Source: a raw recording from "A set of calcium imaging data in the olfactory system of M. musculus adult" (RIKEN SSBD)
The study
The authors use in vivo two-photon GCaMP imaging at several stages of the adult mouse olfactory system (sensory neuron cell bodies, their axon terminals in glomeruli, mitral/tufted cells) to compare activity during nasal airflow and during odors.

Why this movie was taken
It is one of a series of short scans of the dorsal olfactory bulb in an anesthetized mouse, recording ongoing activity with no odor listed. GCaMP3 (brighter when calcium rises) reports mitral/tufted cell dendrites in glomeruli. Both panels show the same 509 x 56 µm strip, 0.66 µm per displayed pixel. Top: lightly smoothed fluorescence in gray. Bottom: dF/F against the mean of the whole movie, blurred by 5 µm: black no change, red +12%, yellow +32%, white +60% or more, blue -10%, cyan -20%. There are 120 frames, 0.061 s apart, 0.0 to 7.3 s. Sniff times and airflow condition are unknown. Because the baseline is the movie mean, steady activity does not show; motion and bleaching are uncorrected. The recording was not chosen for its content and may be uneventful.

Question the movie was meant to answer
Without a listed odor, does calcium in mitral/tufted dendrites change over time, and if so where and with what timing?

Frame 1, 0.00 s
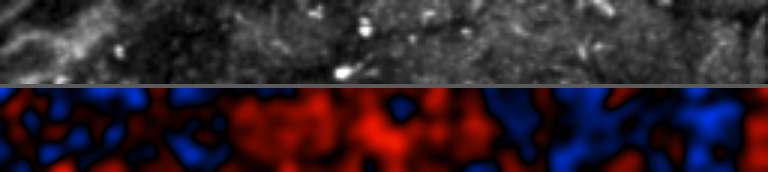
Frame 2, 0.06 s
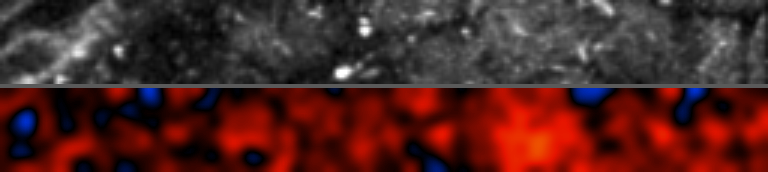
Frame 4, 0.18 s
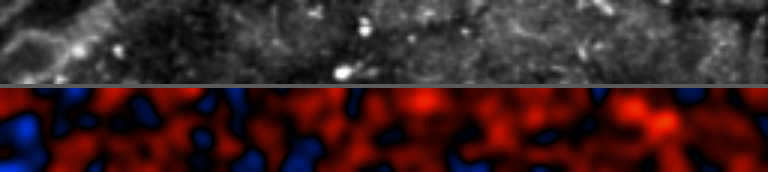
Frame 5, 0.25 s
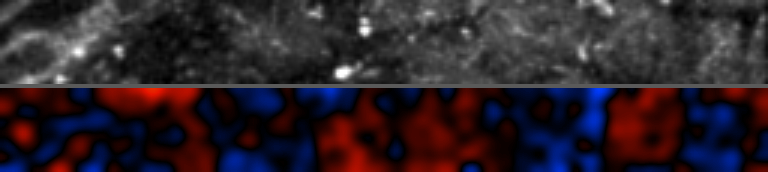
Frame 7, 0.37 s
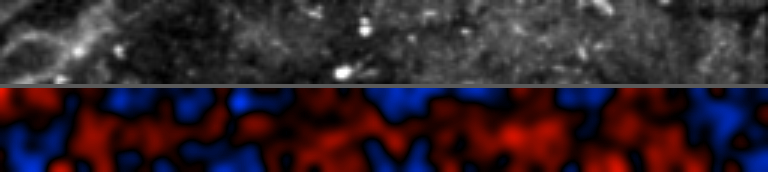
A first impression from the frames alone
Strong and weak cycles seem to alternate, as if a drive near 1.4 Hz lies under the 2.9 Hz beat. Seen: in the far-right kymograph the strongest rises fall near 0.06-0.12, 0.80, 1.47, 2.15-2.27, 3.56-3.62, 4.97, 5.64, 6.32-6.38 and 7.0 s. These are close to multiples of 0.70 s, or two cycles. Cycles in between, near 0.5, 1.1, 2.55, 3.9 and 6.7 s, are weaker. The right block's clearest cycles in the notes (0.06, 0.80, 1.47, 3.56, 6.32 s) also lie an even number of cycles apart. The pattern is imperfect: the rise near 4.3 s is weak where a strong one is expected, and the one near 5.3 s is strong where a weak one is expected. Inference: breaths may alternate in depth, receptors or synapses may recover incompletely after a strong volley, or each breath near 1.4 Hz may give two pulses, one per airflow direction. The last option would change the claim that one cycle equals one breath. Sampling at 5.7 frames per cycle could also create some unevenness.

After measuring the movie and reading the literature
Alternating pulses not shared across olfactory bulb
In one 7-second scan of a mouse olfactory bulb, calcium pulsed about 2.9 times a second, and the suspected alternation of strong and weak pulses was absent from the main active area and present only as an unreplicated hint in one small spot.

No breathing trace came with these files, so whether one calcium cycle is one breath cannot be tested directly. The every-other-cycle claim can be tested, and it fails in 1 of the 2 territories named and in all 6 regions of 2 sibling movies.

The beat is solid: 2.884 Hz, near 0.05 dF/F in the block and the far-right tuft, absent at the left. In the block, odd and even cycles do not differ. The half-frequency part is 3% of the beat (p=0.84), and peak scatter equals that of a simulated constant beat with matched noise. Injected 20% alternation would be found three times in four; 10% would usually be missed. The reader's list omitted low peaks in the strong slots.

The far-right tuft is unresolved. A 1.44 Hz component reaches 21% of the beat and keeps its phase across the tuft and both movie halves. Corrected over the strip, p is 0.018 by amplitude but 0.119 scaled to local noise. Successive peaks do not anticorrelate, three weak cycles come in a row, adjacent regions lack it, and place and frequency were chosen from these same data. I keep it as a hint in one tuft, with no tested mechanism.

Tissue movement offers an indirect breath signal. In the mostly inactive left field, sideways movement occurs at the beat frequency and not at half. Brightness alone could explain less than half of it. Dim windows in the three siblings agree. That disfavours a 1.4 Hz breath, although a breath that moves tissue twice equally would escape, and the movement is too noisy to exclude 20% alternation in depth. Published rates under anesthesia range from 0.79 Hz to 2-4 Hz, so rate alone does not decide.

The display did not make the pattern. A constant beat, averaged row by row and quantised, gives essentially no odd/even difference. The short excerpt of about 21 cycles is the main weakness, because chance alternation in one region is easy.

The best account is a probably breath-locked rhythm of irregular amplitude. Breath-locked calcium without odor is known; the nearest opened paper is PMC7378796. No report of alternation was found, and the source paper was not retrievable. A minute-long recording with nasal flow would settle the tuft.

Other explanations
1. Breaths alternate in depth. Movement shows no half-frequency part, but its power is only 0.23 for 20% and 0.85 for a half-frequency component 50% of the beat. The block's equal cycles are the stronger evidence against. About 4%.

2. Two pulses per 1.4 Hz breath. A 1.4 Hz movement as large as the 2.9 Hz one would be seen (power 1.0) and is not. Block pulses are equal. A breath moving tissue twice with equal size is not excluded. About 8%.

3. A local subharmonic in the far-right tuft (synaptic or inhibitory recovery). For: local size and phase, familywise p=0.018. Against: p=0.119 scaled to noise, no negative lag-1 correlation, no replication. About 12%. The mechanism is untested.

4. Sampling and scan averaging. A constant beat averaged row by row and quantised gives half-frequency amplitude up to 0.00006, odd/even difference up to 0.0003 and peak CV up to 0.063. Rejected as cause of alternation.

5. Motion at 1.44 Hz: largest is 3.4x median at x 320-480, absent at left. Unlikely.

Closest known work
Nearest: PMC7378796 (opened, selected passages). Same: respiration-locked calcium signals without odor in sensory terminals and mitral/tufted cells of anesthetized mice. Differs: inhalation-triggered averages; passages read do not treat alternation.

PMC3610170 (opened, selected passages): one fluorescence fluctuation per sniff in anesthetized GCaMP2 mice; respiration amplitude not modulated systematically. Differs: widefield, 0.79 Hz.

PMC5179112 (opened, selected passages): breath-locked mitral bursts without odor, period 671 ms. Differs: electrophysiology; no alternation in the passages read.

PMC8007577 (not opened, abstract): respiratory drive from mechanosensitive sensory neurons.

Searches for alternation or cycle skipping gave no match. Left as new: only the unconfirmed hint in one tuft.

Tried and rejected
Duplicate frames: none, minimum frame difference 6.6 against median 7.0. Whole-field x motion at 2.89 Hz could be a brightness effect, so it was redone with a gain term at the left and with a brightness-only control. Brightness gain in wide windows exceeds the median at half frequency: 5.6x at main x 480-760, and 9.5x, 11.9x and 7.6x in _27's three windows. In _27 the fitted component is not significant and slow broadband activity is visible, so I read this as slow activity. A 24-window scan put main's half-frequency maximum above all frequencies more than 0.14 Hz away, but few of those are independent. Row-time correction was not applied to the data; it was simulated instead. Bleaching was handled by linear or quadratic detrending. A 7.3 s excerpt has only about 21 cycles, so chance alternation in one place is easy. The 5 um blur and region averaging cannot create every-other-cycle change in time.

